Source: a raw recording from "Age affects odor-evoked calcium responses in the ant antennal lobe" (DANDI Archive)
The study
The authors image odour-evoked calcium signals in the antennal lobe of living clonal raider ants (Ooceraea biroi) to ask whether odour coding differs between young, nurse-like ants (about two weeks) and older, forager-like ants (about two months). Ants received five general odorants, two alarm pheromones or paraffin oil solvent; odours were at 3% or 48%.

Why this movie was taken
It is one of many trials in that collection, not chosen for what it shows. A 15-day-old worker (clonal line B; ie1-DsRed, ObirOrco-QF2, 15xQUAS-GCaMP6s) gets 3% ethylpyrazine, a general odorant, triggered from 2.4 to 7.4 s. GCaMP6s reports calcium in Orco-positive olfactory sensory axons in the glomeruli. Right lobe; up is lateral, right is anterior. Two-photon, 40 volumes 1.21 s apart, 0 to 47.18 s; 0.385 µm per pixel. Top row: mean of 4 planes, 25-70 µm deep; bottom: 4 planes, 85-130 µm. Left: fluorescence, contrast set separately by row. Right: dF/F against the first 3 volumes (dark grey none, brighter a rise, black a fall). Only 8 of 33 planes are used, so some glomeruli are missed. Planes are aligned in x and y only; depth shifts can cause flicker or lobe-wide mottling, and bleaching slow dimming.

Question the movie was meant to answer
Does calcium in the antennal lobe change around the odour delivery, and if so where, when and for how long?

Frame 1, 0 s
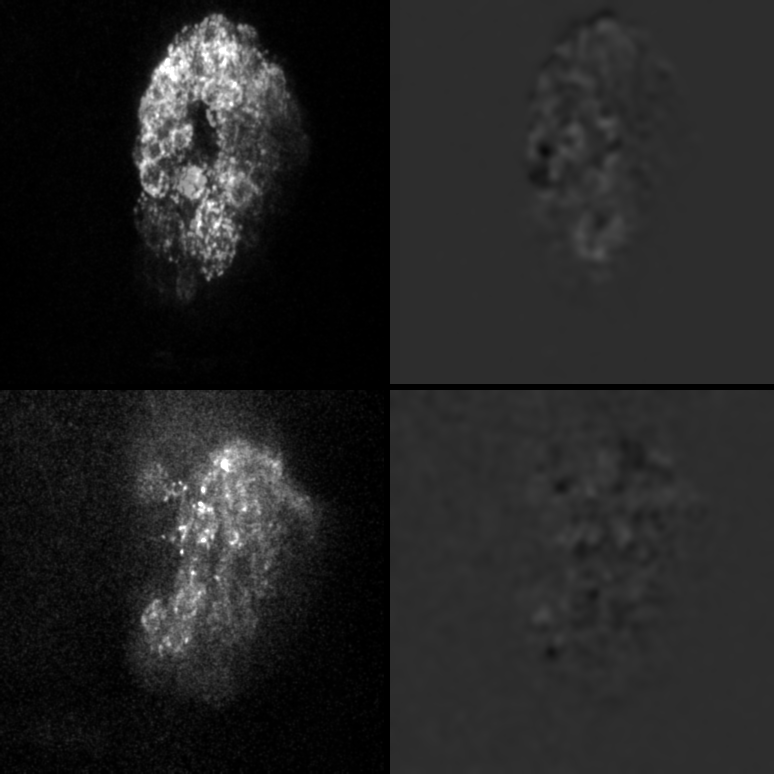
The axon terminals of Orco-positive olfactory sensory neurons fill this antennal lobe, and before any odour arrives they are at rest. Each neuron's cell body sits in the antenna. In insects generally, neurons sharing a receptor converge on one glomerulus, where they synapse onto projection and local neurons. Clonal raider ants have roughly 500 glomeruli, so an odour's identity could be carried by which few become active. An odorant opens receptor-Orco channels, spikes travel down the axon, and calcium enters the terminals to drive transmitter release; GCaMP6s reports that calcium, with a decay lasting seconds.

In the shallow planes the terminals form packed, rounded glomeruli, some with brighter rims, around a core with little labelled axon. Deeper, signal is weaker and partly streaked, probably axon bundles, with a cluster of glomeruli at the posterior-medial end. This resting brightness reflects indicator amount and basal calcium, not odour activity.

The dF/F maps show only faint, mixed rises and falls, the strongest dips at the posterior edge of the shallow lobe. Because this volume belongs to its own baseline, such mottling is probably noise, slight movement or spontaneous fluctuation. Ethylpyrazine, triggered at 2.4 s, will test whether particular glomeruli respond, and for how long.

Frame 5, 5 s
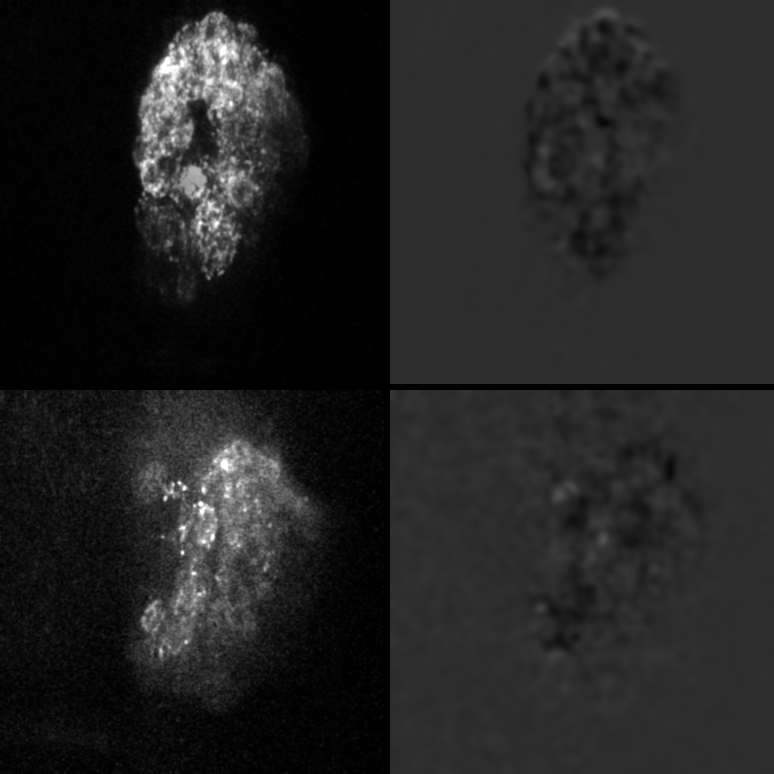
Two volumes into the ethylpyrazine trigger, no glomerulus shows a convincing calcium rise, so the sensory terminals in these planes remain close to rest. The shallow lobe instead shows a patchy fall, about 4% on average by 5 s, spread over many glomeruli. The ringed glomeruli along its posterior edge have also changed appearance, and the spots that dipped there at 0 s now border a faint arc of rise. That pairing fits a small depth shift of the brain better than odour-driven inhibition, and it supports the earlier reading of that mottling as movement. The deep posterior-medial glomeruli begin to darken at 4 s, in the same two volumes, so they may be sharing that shift.

In the deep planes, a small patch near the posterior edge is slightly raised at both 4 and 5 s, but it is hardly stronger than the mottling before odour, so it is only a candidate.

Odour may still be reaching the antenna, since the trigger marks the command rather than arrival. Alternatively, 3% may recruit few receptors, or responding glomeruli may lie in unsampled planes.

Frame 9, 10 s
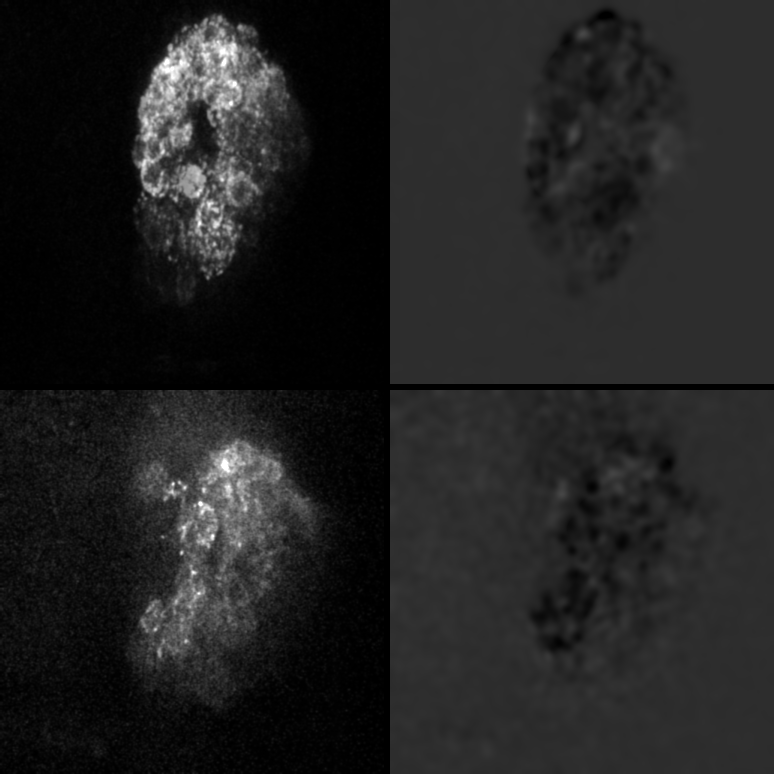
A small group of Orco-positive terminals on the shallow anterior flank begins to brighten just after the ethylpyrazine trigger closes, probably because odour-driven spikes are now bringing calcium into them. The patch is about 10 µm across, roughly one visible glomerulus. It stays near baseline through 7 s, then stands about 17% above it at 8 s and 25% at 10 s, while its surroundings fall by 8-10%. A compact rise against a falling background is what a few odour-tuned inputs would give. Its late start could reflect slow odour arrival, or the depth shift at 6-7 s could have hidden an earlier one.

Elsewhere the falls deepen. In the shallow lobe they are strongest toward the medial end at 6-8 s and along the posterior edge and core by 10 s, while several glomerular rims become sharper from 8 s, again pointing to movement. The deep posterior-medial glomeruli stay lowered. Presynaptic inhibition could reduce terminal calcium, but movement or bleaching is at least as likely.

The candidate deep patch, a beaded cluster of terminals near the posterior edge, exceeds the pre-odour mottling modestly through 8 s but is back at baseline by 10 s, too abruptly for GCaMP6s to have followed decaying calcium. A faint rise at the deep lateral end appears mainly at 10 s.

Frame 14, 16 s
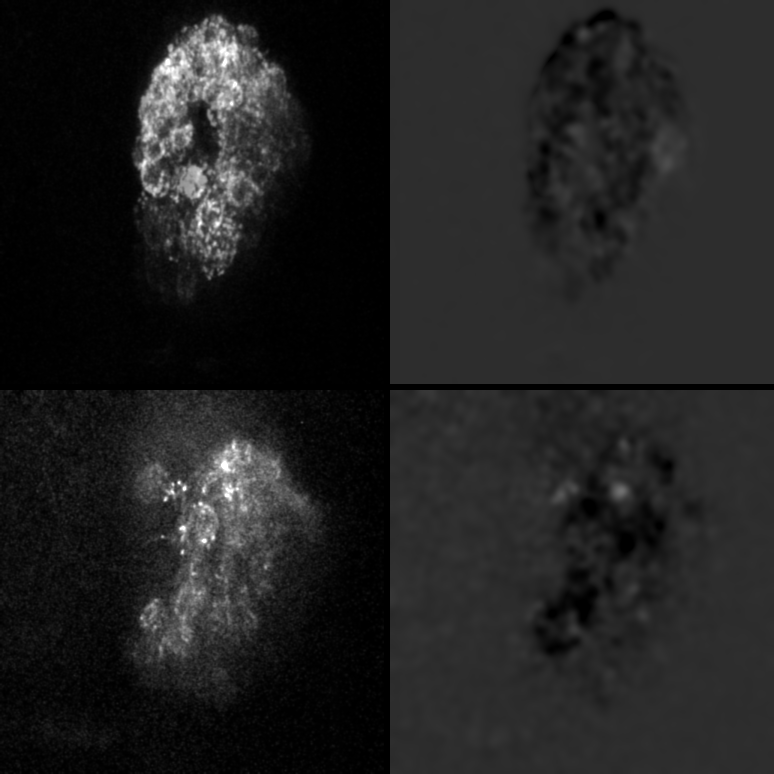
The anterior-flank terminals climb to a plateau about 35-45% above baseline between 11 and 16 s, the clearest calcium rise in these planes and probably a response to ethylpyrazine. The rise stays in one glomerulus-sized patch while its surroundings sit 8-14% below baseline. Through these volumes the rest of the shallow lobe looks much as it did before odour, so a change of depth does not easily explain it. Continued growth after the trigger ended at 7.4 s suggests lingering odour at the antenna, slow receptor closing or accumulated calcium, with the indicator's slow decay adding to it.

A few small deep sites also brighten. A compact spot inside the lateral part of the deep lobe appears by 11 s and reaches about 40% by 16 s. Its smooth rise resembles the flank's, so a response in a few terminals is possible; but new bright puncta stand there by 16 s, beads along the medial strand have disappeared, and falls deepen beside it, so different terminals drifting into focus is at least as likely.

The beaded posterior cluster flickers between baseline and a modest rise, which weakens the case for its earlier rise as an odour response. Shallow falls keep shifting between glomeruli, unlike stable odour-driven inhibition.

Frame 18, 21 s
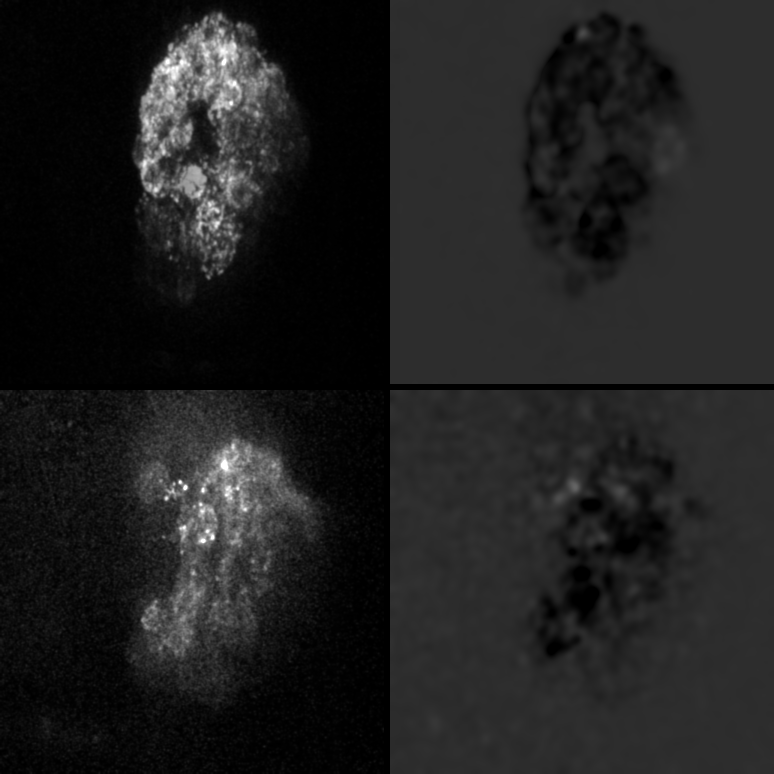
The anterior-flank terminals hold their probable ethylpyrazine response more than 13 s after the trigger ended, but lobe-wide movement now cuts into it. The patch stands near 40% above baseline at 17 and 19 s and drops to 13-18% at 18 and 21 s, in the same volumes in which falls deepen across the shallow lobe. Calcium would not normally clear and return within one volume, so the dips are probably depth shifts laid over a sustained signal. GCaMP6s decay alone would hardly last this long, so calcium in these terminals is probably still being renewed, perhaps by lingering odour.

The lateral deep spot fades to about half its earlier rise by 21 s, while the beaded posterior cluster keeps a modest rise. Neither can be assigned to odour.

The medial shallow glomeruli darken most by 21 s, but similar falls had spread across the lobe at 18 s and eased at 19 s. Lasting depletion of terminal calcium would not readily reverse within one volume. Meanwhile, posterior glomeruli that showed clear rings at 16 s lose their rims by 21 s, so the plane is probably cutting them at a different depth.

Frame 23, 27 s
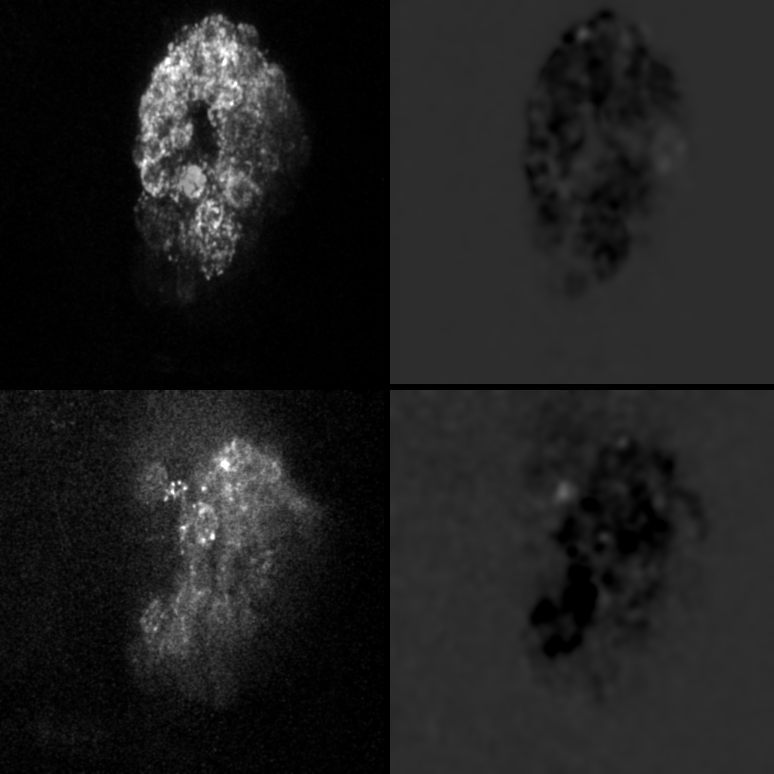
The anterior-flank terminals are now losing calcium slowly, 14-19 s after the trigger ended, as a response to a brief odour should. In the better volumes, at 22 and 24 s, the patch stands about 27% above baseline, down from about 40%, and it drops to 12% at 25 s when the shallow falls return. The decline is gradual beneath these swings, unlike the abrupt changes elsewhere.

No other glomerulus joins it; the main other change is a further fall in the deep posterior-medial glomeruli. Their loss spreads from a few spots at 21 s to most of the cluster by 22 s, then holds through 27 s. Bleaching alone should be more gradual and widespread, so these glomeruli have probably slipped partly out of the sampled depth. Reduced basal calcium, for example through presynaptic inhibition, remains possible, but so late an onset gives little link to ethylpyrazine.

The shallow falls ease at 22 and 24 s, return at 25 s and ease again at 27 s, while posterior glomeruli regain their sharp rims by 27 s. Such reversibility supports repeated depth shifts. The beaded posterior cluster changes shape and strength from volume to volume, consistent with refocusing.

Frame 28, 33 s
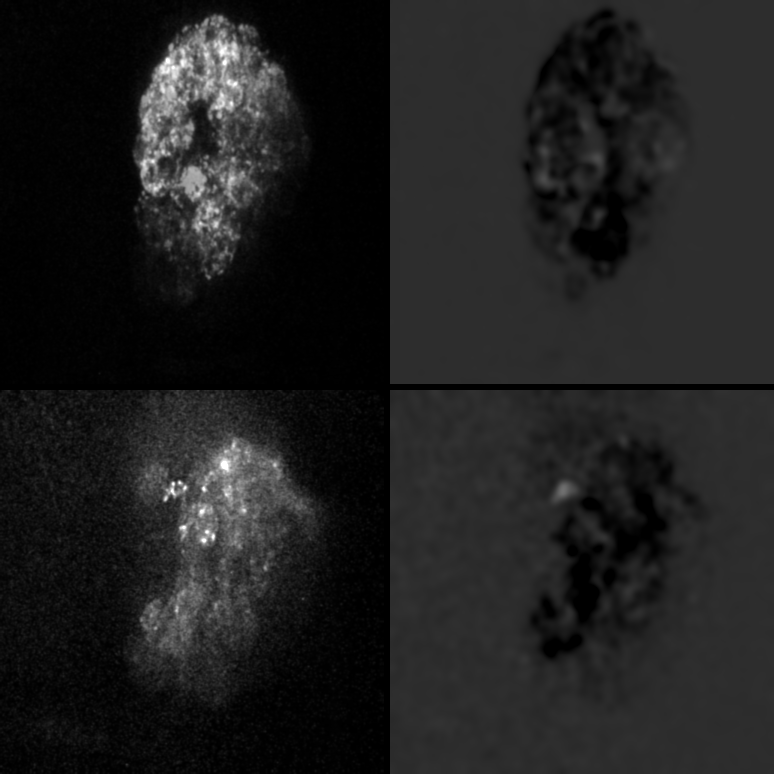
The anterior-flank terminals stay modestly raised 20-25 s after the trigger ended, at 13-28% above baseline and more mottled by 33 s, so their probable response is weaker than at 12-19 s but not over. No new odour-like rise appears elsewhere.

Instead, distant glomeruli now change together. At 27 and 29 s, the deep posterior-medial glomeruli are darkest, the beaded posterior cluster is only a compact rise and the shallow medial glomeruli are less lowered. At 28 s and from 30 to 33 s, the deep loss partly lifts while the beaded rise broadens and the shallow medial fall deepens.

Such coupling, with opposite signs and switching within one volume, fits a brain rocking between two depths better than separate calcium signals or inhibition. It also weakens the case for a sustained calcium rise in the beaded cluster. By 33 s the posterior shallow glomeruli have again lost their sharp rims, and small rises appear among them, as expected if different terminals enter the plane. The flank does not switch with this rocking in the same way: it stays raised in both states, which favours real calcium there.

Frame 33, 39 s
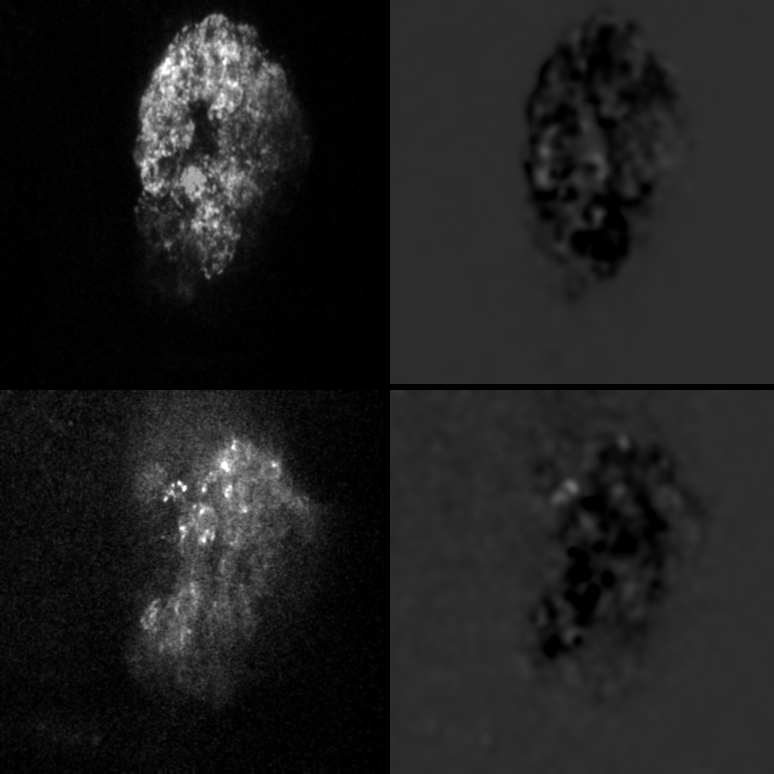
The anterior-flank terminals continue a slow decline 26-32 s after the ethylpyrazine trigger ended, toward the end of their probable response. The patch stands 9-19% above baseline and is still raised at 39 s, though mottling around it makes it harder to see. Its loss since the plateau has been gradual, as expected if odour clears and calcium in the terminals is pumped out.

Movement, by contrast, acts abruptly. Falls deepen across the shallow lobe at 39 s after easing at 35-38 s, and the glomeruli blur and change appearance within one volume. The deep lobe shifts at the same time: its posterior-medial glomeruli become crisper, their loss breaks up, and a small rise appears at their medial edge, so terminals there are probably returning to focus. This repeats the opposite shallow and deep changes seen earlier.

The beaded posterior cluster does not follow that pattern: its rise splits into separate beads instead of broadening. Refocusing of individual terminals could do this, so the rocking is probably not a simple two-position switch.

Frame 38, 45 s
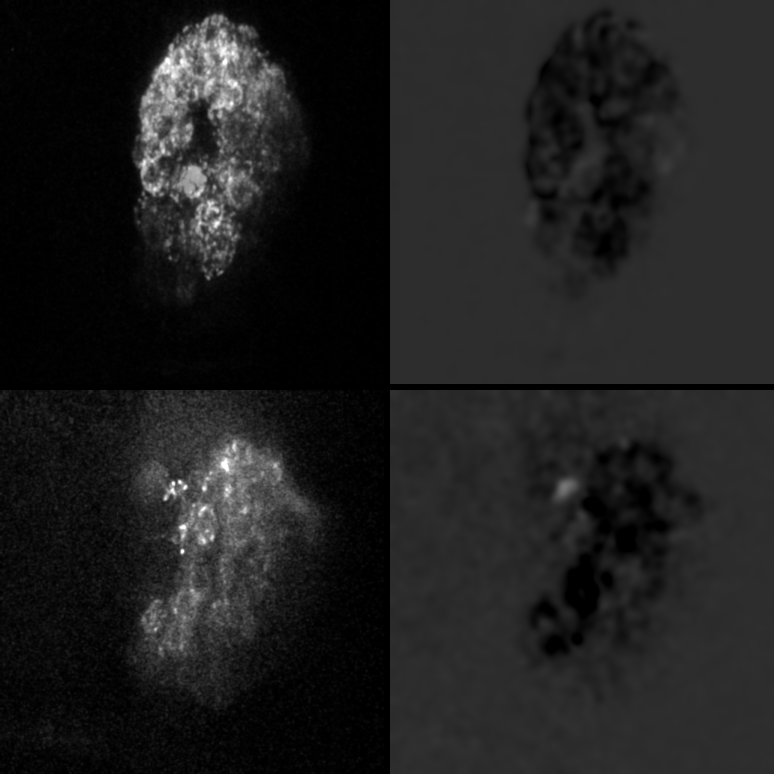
The anterior-flank terminals have nearly finished their probable response 32-38 s after the ethylpyrazine trigger ended. The patch is about 15% above baseline at 40 s, drops to baseline at 41 s with a strong shallow fall, and returns only to 6-11% by 42-45 s. At 42-45 s the surrounding glomeruli sit at nearly the depth they had at 12-17 s, when the patch was about 40% up; focus is therefore similar but the signal is mostly gone, which is strong evidence that calcium, not depth, made it rise and fall.

The brain makes its largest shift of the recording at 40 s, when shallow glomeruli look least like their baseline and the beaded posterior cluster is at its brightest. The shallow medial glomeruli stay strongly lowered through 41 s, then partly recover by 42-45 s. Sharp rims return to the posterior and medial glomeruli as small rises among them vanish, so the earlier terminals have probably come back into focus.

Meanwhile the deep posterior-medial glomeruli lose their small rise and darken slightly, while the beaded cluster regains one compact rise. Opposite shallow and deep changes thus recur, though the beaded rise is much stronger than at 27 and 29 s. The milder, more even shallow fall left when rims are sharp could include bleaching.

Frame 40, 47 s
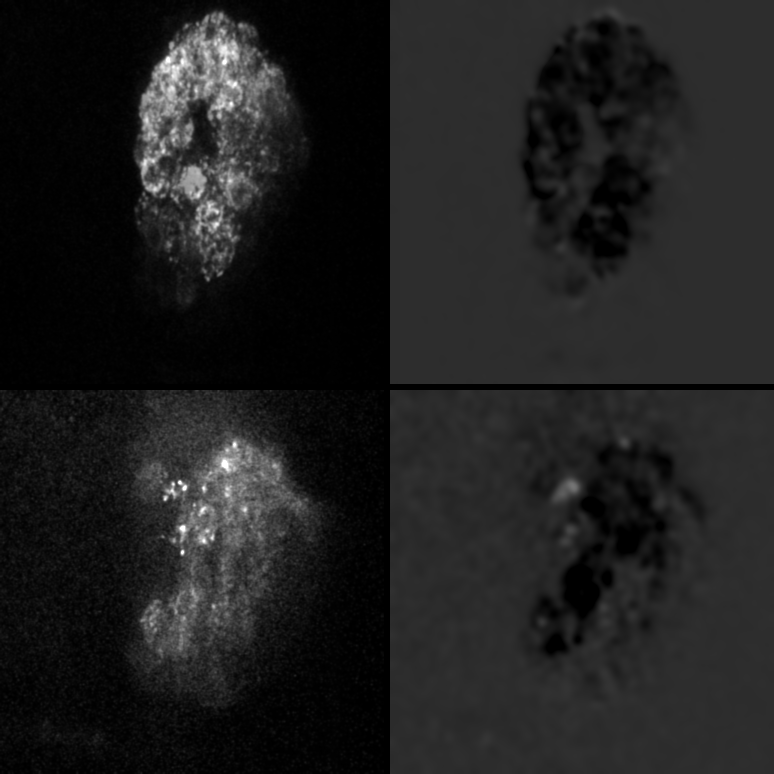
The anterior-flank terminals return to baseline by 47 s, almost 40 s after the ethylpyrazine trigger closed, ending the one probable odour response in these planes. Their surroundings stay about 16% below baseline, so the patch may keep a trace of calcium hidden under bleaching or movement.

The shallow glomeruli, partly recovered at 45 s, darken again by 47 s, most strongly in the medial group. The deep posterior-medial glomeruli stay strongly lowered, though a speck of rise appears among them. The beaded posterior cluster remains raised, and small rises appear on the neighbouring terminals by 47 s. This resembles the other recurring state only in part, so tissue movement is probably more complex than rocking between two depths, perhaps with tilt and some bleaching. The beaded cluster's lasting rise is probably refocused terminals, since it never followed the odour's timing.

The trial therefore shows one glomerulus-sized site that rose just after the odour, peaked at 12-19 s and slowly recovered. Its shape and time course suit a weak response in one or a few glomeruli, but solvent trials are needed to confirm it. Responses in unsampled glomeruli remain possible.

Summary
Orco-positive olfactory sensory neurons carry odour signals from the antenna to terminals packed in glomeruli. There, calcium entry drives transmitter release, and GCaMP6s reports that calcium. Which glomeruli become active could signal odour identity.

At 0 s the terminals rested, with only faint mottling. During the 2.4-7.4 s ethylpyrazine trigger no site rose clearly, and patchy falls spread. Then one glomerulus-sized patch on the shallow anterior flank brightened: 17% above baseline at 8 s, 25% at 10 s and about 40% at 12-19 s, before declining to 10-28% at 25-39 s and to baseline by 47 s. Its neighbours fell by 8-20% over most of this time. A probable calcium response in one or a few glomeruli explains this best.

Falls elsewhere eased and returned within a volume or two as glomerular rims sharpened or blurred, and deep posterior-medial glomeruli stayed lowered. Movement in depth probably caused most of this, with some bleaching. A deep beaded cluster rose slightly at 4-8 s, was at baseline at 10 s, then flickered and was strongest at 40 s. Presynaptic inhibition remains possible but unsupported by the timing.

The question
Calcium probably did change around the odour delivery, in one place: the anterior flank of the shallow lobe, from about 8 s, peaking at 12-19 s and lasting until about 45 s. Movement can dim this patch for single volumes, as at 18 and 21 s, but does not easily explain it: volumes at 12-17 s and at 42-45 s show the other glomeruli at nearly the same depth, yet the patch is about 40% up in the first and 6-11% in the second. A second 3% ethylpyrazine trial in this ant gave a rise of up to about 20-30% at the same flank from 8 s, and two other ants gave about 40% and 80% there from 5 s. With ethanol, the same site in this ant brightened briefly at 5-8 s along with much of the lobe, and was below baseline after 12 s. No solvent trial was compared, so the response is probable rather than proven. A start before 8 s could have been hidden by the depth shift at 6-7 s, and responses in unsampled glomeruli remain possible. The beaded cluster did not follow the odour.

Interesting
1. The flank response started later in this ant, in both trials, than in two others (8 s against 5 s), and outlasted the odour by more than 30 s. Odour may reach or leave the antenna slowly, or weak drive may take longer to show. I am fairly confident of the response, but not of the reason for the delay. Measuring odour at the antenna, with solvent trials and all 33 planes, would test it.

2. Several shallow glomeruli look ringed, whereas one beside the core looks evenly filled throughout. Sensory axons may innervate glomeruli differently, rim only or throughout. The explanation is uncertain: sectioning depth changes rims, and the filled glomerulus is so flat and fades so little that its signal may be clipped in one plane, which could also hide a response. Lower-power, high-resolution stacks with synaptic and projection-neuron labels would distinguish these.

3. Shallow medial and deep posterior-medial signals often changed in opposite directions (27-45 s). The brain may be moved by muscle, gut or haemolymph pressure. I am fairly confident of movement, but its source is a guess. Faster imaging with a calcium-independent label and simultaneous video of the body would test this.

